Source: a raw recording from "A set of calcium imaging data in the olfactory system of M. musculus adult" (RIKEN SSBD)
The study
In vivo two-photon GCaMP imaging of the adult mouse olfactory system, from sensory neurons to mitral/tufted cells, comparing activity during nasal airflow and during odors at several dilutions.

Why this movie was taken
It is one trial of a concentration series (octylamine, probable phenethylamine, blanks) in a living tracheotomized mouse, made to compare odors and dilutions. The odor here is octylamine 1:300 (read from the file label). GCaMP3 (brighter when calcium rises) is in mitral/tufted cells, inferred to be their dendrites in glomeruli. Artificial sniffing, one cycle per 0.6 s (inferred). Both panels show the same 509 x 24 µm strip, 0.66 µm per pixel, enlarged 3x. Top: fluorescence, fixed contrast, lightly smoothed. Bottom: dF/F against the 48-53 s mean, 4 µm blur: black no change, red +30%, yellow +80%, white +150% or more, blue -25%, cyan -50%. 207 frames, 0.106 s apart, each the mean of 3 scans, cover 48.0-69.8 s of a 73 s recording. Stimulus times are not recorded; onset near 55 s is inferred from other trials, offset unknown. No breathing trace; no motion or bleaching correction; detector offset not subtracted.

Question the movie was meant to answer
Does mitral/tufted calcium signal change during this odor trial and, if so, where along the strip, when, in which direction, and with any relation to the sniff cycle?

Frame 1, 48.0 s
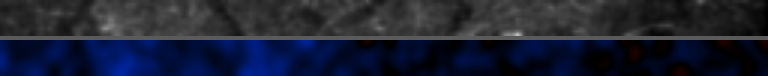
Mitral and tufted cells are the output neurons of the olfactory bulb. Each usually sends one apical dendrite into a single glomerulus, where its tuft receives glutamate from sensory axons that share one odorant receptor. Local periglomerular, short-axon and granule cells inhibit these outputs, so an odor can raise or lower their firing. GCaMP3 reports the resulting calcium, with a lag of a few hundred milliseconds. The experiment asks which glomerular tufts octylamine, an amine, excites or suppresses, and whether any response follows the 0.6 s artificial sniffs; airflow alone can also drive sensory neurons in other studies.

The system is now in its pre-odor state, if onset is near 55 s as inferred. GCaMP3 shows finely textured neuropil divided by dark gaps, probably several neighbouring glomeruli separated by their borders or by vessels. Calcium signal is modestly below the 48–53 s mean over much of the strip, most clearly in two patches of the brighter neuropil, while the dim end is near baseline with weak positive specks, likely noise. The dip may be a trough between sniff-driven rises, since the baseline averages over several cycles, but one frame cannot separate that from slow drift or slight tissue movement.

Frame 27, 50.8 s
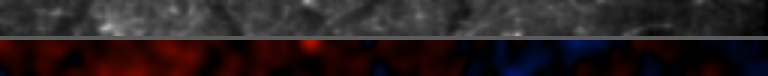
Before the inferred odor onset, calcium in the mitral and tufted tufts already swings once every 0.6 s, with no sustained change. In the bright neuropil GCaMP3 peaks near 48.3, 48.9, 49.5, 50.1 and 50.8 s and dips at 48.0, 48.6, 49.2, 49.8 and 50.4 s. The first dip was therefore one trough of this rhythm, not slow drift.

Airflow-driven sensory input is the probable cause. The period matches the inferred artificial sniff, the blank trial of the same series carries the same swing, and in other work airflow without odor locks receptor neurons and output cells to the sniff, partly through mechanosensation [PMC7378796]. The swing is about ±8–10% in the first bright patch, ±5% in the middle neuropil and nearly absent in the dim end. The bright neuropil beside the dim end follows the early cycles but skips the one at 50.1 s and is still low at 50.8 s, perhaps because its glomeruli receive weaker airflow input or different inhibition. The tissue shifts sideways by less than 0.1 µm at this rhythm, though a small focus shift could still add to it.

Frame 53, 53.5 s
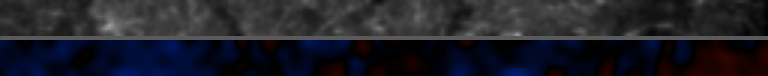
The mitral and tufted tufts keep following the sniff rhythm, with no sustained excitation or suppression before the inferred odor onset. GCaMP3 in the first bright patch peaks at 51.3, 51.9, 52.4 and 53.1 s and dips at 51.0, 51.6, 52.2, 52.8 and 53.4 s, reaching about ±10% at most, and by 53.5 s it is starting up from the last of these dips.

One swing per 0.6 s, cycle after cycle, fits airflow driving receptor neurons at each sniff and leaves no need for a slower rhythm. Each glomerulus starts again from much the same level, so this resting drive neither builds up nor fades from sniff to sniff.

The bright neuropil near the dim end rejoins the swing at about ±3–5%, so its glomeruli do sense the cycle, only more weakly. The dim end varies by about 2% at most, which is within noise; its slight rise at 53.5 s is not a response.

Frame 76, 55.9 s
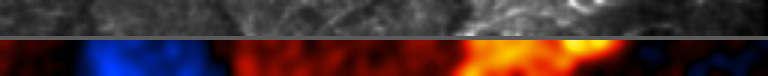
Octylamine has probably reached the nose, and the glomeruli now respond in opposite directions. The sniff swing continues to 54.9 s; then, between 55.2 and 55.5 s, mitral/tufted tufts in the neuropil beside the dim end fire strongly. GCaMP3 there climbs about 75–90% across roughly 95 µm, near the width of one glomerulus, and stops sharply at the dark borders. Sensory axons whose receptor binds octylamine probably drive these tufts.

The first bright patch does the reverse. It dips at 55.2 s, misses the sniff peak due near 55.5 s, and by 55.8 s averages about 17% below baseline, deeper than its usual troughs near -10%. Its airflow-driven excitation has probably been cut, either by local inhibition or by weaker glutamate release from its sensory axons; in other work suppressed output cells nearly always receive less glutamate [PMC8059884]. Opposite changes in bounded patches, with the texture in place, argue against tissue movement.

The excited domain falls to about +43% at 55.8 s, least in the curved bright processes at its edge, then turns up again at 55.9 s with the next cycle. In that same instant the middle neuropil, near baseline until 55.8 s, starts to rise. The dim end shows no response.

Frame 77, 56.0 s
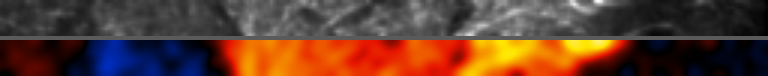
The middle neuropil's mitral and tufted tufts now join the excitation abruptly. Within about 0.1 s their GCaMP3 signal climbs from roughly +10–15% to +35–50% across about 150 µm, enough for one large or two adjacent glomeruli, while the tissue texture stays in place. The response is delayed, then fast.

The jump follows the first domain's excitation by roughly one 0.6 s sniff, and that domain brightens slightly again, so a second odor-laden sniff probably drives both. The middle glomeruli may have needed more odor to reach threshold. In other work, external tufted cells, electrical coupling and glutamate spillover make a glomerulus's tufts fire together, which could explain the simultaneous rise.

The first bright patch stays suppressed right up to the excited territory's sharp edge, so its inhibition persists through this surge, and the dim end remains unresponsive.

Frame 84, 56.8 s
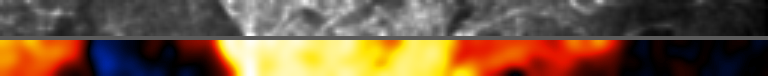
Octylamine is recruiting more glomeruli while the first responder fades. The middle domain's mitral and tufted tufts climb in two steps: GCaMP3 reaches about +70% by 56.3 s, dips, then jumps again at 56.6–56.8 s to beyond +100%, nearly +150% at its sharp edge. The jumps are about 0.6 s apart, supporting excitation by successive sniffs, with calcium building because each rise starts before the last has decayed.

A new domain at the end opposite the dim one, only about 10% up until 56.5 s, reaches roughly +40–55% with the latest jump. It may need more accumulated odor or be released from inhibition.

The first responder weakens from sniff to sniff: its peaks run about +76%, +58% and +41% at 55.5, 56.1 and 56.7 s. Because like phases are compared, sniff phase cannot explain the fade; inhibition or receptor adaptation is likelier. The suppressed patch still rides the sniff from its lowered level, about -8% at 56.1 s, -12% at 56.4 s and -3% at 56.8 s, so its brief rises are sniff peaks more than a recovery. The half toward the middle domain is the less suppressed, where scattered light from bright neighbours could contribute. The dim end remains unresponsive.

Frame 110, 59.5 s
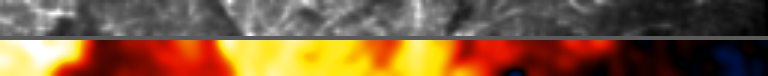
The suppressed glomerulus climbs out of inhibition into excitation one sniff at a time. Its mitral/tufted peaks step up from about -3% at 56.8 s to +1% at 57.4 s, +8% at 57.9 s, +19% at 58.6 s and +33% at 59.2 s, and its troughs climb too, from -10% at 57.0 s to +20% at 59.4 s. The switch is therefore a ramp spread over several cycles, not one rebound burst. Separate bright specks appear within its neuropil while the neighbouring middle domain grows no brighter, so scattered light is unlikely to explain it. Weakening inhibition or accumulating sensory drive could; in other work glutamate input to some glomeruli also facilitates over repeated inhalations [PMC8059884].

The domain at the far end, beyond this patch, climbs from about +50% to +115% by 57.6 s and then creeps toward +130%, with +150% in its core, becoming one of the strongest, though late, responders. Its sniff swing is small beside its sustained rise.

The middle domain swings strongly with each sniff, between about +110–120% and +85–90%, so its drive is still delivered in pulses. One thin process in it, probably a dendrite, brightens at 59.0–59.2 s while its flanks change little. The first responder settles into swings of about +15–35%, suggesting reduced but continuing drive. The dim end remains unresponsive.

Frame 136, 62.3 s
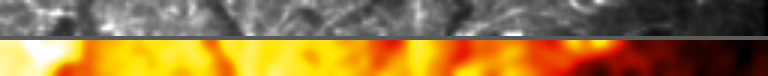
Activity is abruptly redistributed at about 61.2 s, probably because the odor stops. Until then the once-suppressed glomerulus keeps stepping up with each sniff, its mitral/tufted peaks rising from about +46% at 59.9 s to +74% at 61.0 s and +86% at 61.5 s, as fading inhibition or accumulating drive would look; it then levels off near +84%.

At 61.2–61.5 s the dim end brightens for the first time, about +17–20%, some fifteen times its noise, and fades by 62.2 s. The same brief burst appears near this time in three other odor trials of the series but not in the blank, and the texture holds, so an odor-off response is likelier than movement; off responses are known in some glomerular regions [PMC3578271].

The first responder fires again with two sniffs, peaking near +48% at 61.5 s and +75% at 62.1 s, as strongly as at its start, then is falling by 62.3 s. A small process within it, at or slightly below baseline around 58–60 s while its surroundings were excited, becomes very bright. This revival weakens my idea of lasting receptor adaptation; release from inhibition or a drop in odor concentration fits better. The middle domain meanwhile steps down, its average over a cycle falling from about +92% to +67%. The far-end domain only edges down, to about +125%, so drive has not collapsed everywhere.

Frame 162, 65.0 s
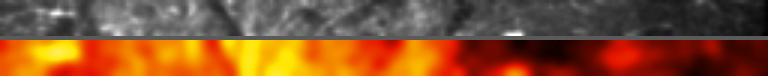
The glomeruli are shutting down separately. The first responder's mitral/tufted tufts stop their second burst: GCaMP3 falls from about +53% at 62.3 s to +21% by 63.1 s and +15% by 64 s, close to indicator decay after a drop in firing, and its sniff swing almost disappears. One small process within it stays about 50% up, probably a dendrite from a cell still firing.

The middle tufts, by contrast, neither weaken nor rebound. They swing between about +50–55% and +80–85% with every sniff and their average over a cycle holds near +68%, so remaining odor, airflow or heightened excitability still drives them in pulses. The once-suppressed glomerulus keeps the same rhythm while its peaks decline gradually, from about +83% to +69%.

The far-end domain runs down through the whole interval, from about +127% to +113% by 63.3 s, +85% at 64.6 s and +59% at 65.0 s. That is far slower than the first responder's fall, so its firing is probably waning rather than stopping at once. Odor may be clearing, but these staggered losses suggest receptor input and local circuits also set each glomerulus's duration.

A patch at the border of the dim end climbs steadily from about +17% to +30%, far above its noise, so a slow late response is starting there.

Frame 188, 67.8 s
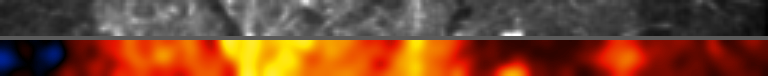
The far-end glomerulus, one of the strongest late responders, has shut off while its neighbours keep firing. Its mitral/tufted GCaMP3 signal falls from about +55% at 65.3 s to +13% by 66.0 s, near what indicator decay would give once firing stops, and reaches baseline by 67 s. It ends about 3% low, with patches near -10%, but the same region sits equally low at this time in the blank trial, so slow drift or bleaching explains this as well as any inhibition after prolonged firing.

The middle and once-suppressed tufts rise and fall together every 0.6 s, with peaks near 65.2, 65.8, 66.4, 67.0 and 67.7 s, so sniff-locked input continues. Both lose strength slowly: the middle peaks slip from about +80% to +68% and the once-suppressed peaks from about +61% to +46%. In the middle domain one thin process, probably a dendrite, stays prominent as its surroundings dim, so cells sharing this neuropil probably stop at different times.

The first responder stays near +15–20% apart from its small bright process. The patch at the dim end's border strengthens to about +40%, supporting a late response, and the rest of the dim end sits about 10% up.

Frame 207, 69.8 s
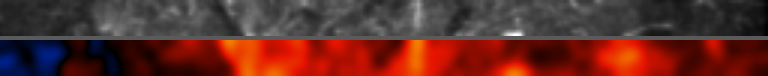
The once-suppressed glomerulus is now losing its excitation, while the middle domain still fires with each probable sniff. Mitral/tufted calcium in the once-suppressed tufts loses height cycle by cycle: its peaks drop from about +43% at 68.2 s to +35% at 68.8 s and +26% at 69.4 s, and its troughs from +26% at 68.0 s to +10% at 69.2 s and +7% at 69.8 s. Its drive is probably fading, or inhibition is returning.

The middle domain shares the 0.6 s swing at a higher level, with peaks of about +65%, +62% and +58% and troughs sinking from +42% to +30%, so it is fading too but much more slowly. A rhythmic focus shift could add to the swing, but the first responder, which lies beside it, now barely swings. The middle domain's thin process stays prominent.

The far-end domain stays about 4–7% below baseline, no lower than the blank trial's own drift makes convincing, so it is simply silent again. The first responder remains near +15–20% apart from its small bright process, while the patch at the dim end's border holds near +40–45%, supporting a late, sustained response. Activity is therefore still ending separately in each glomerulus.

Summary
Mitral and tufted tufts combine odor-specific sensory drive with local inhibition, so one odor can excite some glomeruli and silence others. From 48 to 55 s, GCaMP3 swung by up to about ±10% once per 0.6 s, the inferred sniff period. At 55.2–55.5 s, probably as octylamine arrived, tufts beside the dim end rose about 75–90%, while the first bright patch missed its sniff peak and sank to about -17%. The middle domain jumped at 56.0 s and again at 56.6–56.8 s, passing +100% as the first responder faded. The far-end domain joined at 56.6–56.8 s and reached +115% by 57.6 s, later about +130%. The suppressed glomerulus climbed sniff by sniff, positive from about 58 s and near +86% at 61.5 s. At 61.2 s, probably odor offset, the dim end flashed, the first responder fired two strong bursts (+48%, +75%) and went quiet by 63 s, and the middle domain stepped down to a steady, sniff-pulsed level. The far-end domain ran down from 62 s and was silent by 67 s. At 69.8 s the middle domain was still pulsing, and a late patch at the dim end's border persisted. Timing therefore differed between neighbouring glomeruli, probably through both receptor input and local circuits.

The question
Yes: calcium changes strongly from about 55.2 s, in bounded domains and in both directions. The 55.9 s frame shows opposite responses, 56.8 s shows recruitment with the first patch still low, 65.0 s shows that patch excited, and 69.8 s shows unequal endings. The dim end is silent until 61.2 s, then flashes and later sits about 10–15% up. The sniff relation is clear in timing: a 0.6 s swing is present before odor, grows to about ±15% in the middle domain, nearly vanishes in the first responder after 63 s, and is small in the far-end domain. There is no breathing trace and focus shifts are not excluded, but lateral movement at that rhythm is below 0.1 µm. The blank trial shows the sniff swing and only a weak far-end rise (peaks near +20%), and the 1:900 octylamine trial repeats the suppression, the recruitment and the late patch, so octylamine is the likely cause. Stimulus times are not recorded, and the unsubtracted detector offset makes percentages approximate.

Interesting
1. One glomerulus turns from suppression (55.2–57 s) to excitation (from about 58 s), rising a step with each sniff. Inhibition may fade, or sensory drive may build up. Other work finds that suppressed output cells usually receive less glutamate, and that some glomeruli receive facilitating input [PMC8059884]. I am confident of the switch, not its cause. Repeat trials could vary odor duration and dilution, image glutamate or sensory-axon calcium in the same glomerulus, and block GABA receptors locally.

2. At about 61.2 s the dim end flashes, the first responder fires again as strongly as at its start, and the middle domain steps down. The flash recurs near this time in three other odor trials and not in the blank, so odor offset is likely. The first responder's second burst could come from release of inhibition or from the odor falling back into its preferred range. Confidence in offset is fairly high, in mechanism low. Varying odor duration with a recorded valve signal would test the first, and silencing short-axon cells the second.

3. Single thin processes keep signalling apart from their surroundings, one in the middle domain and one within the first responder (65.0, 69.8 s). Sister cells sharing a glomerulus may fire for different durations, as recordings from identified sister cells suggest for many odors [PMC5890244]. Confidence is moderate, since focus shifts could mimic this. Sparse labelling with volumetric imaging, or recordings from paired sister cells, would test it.

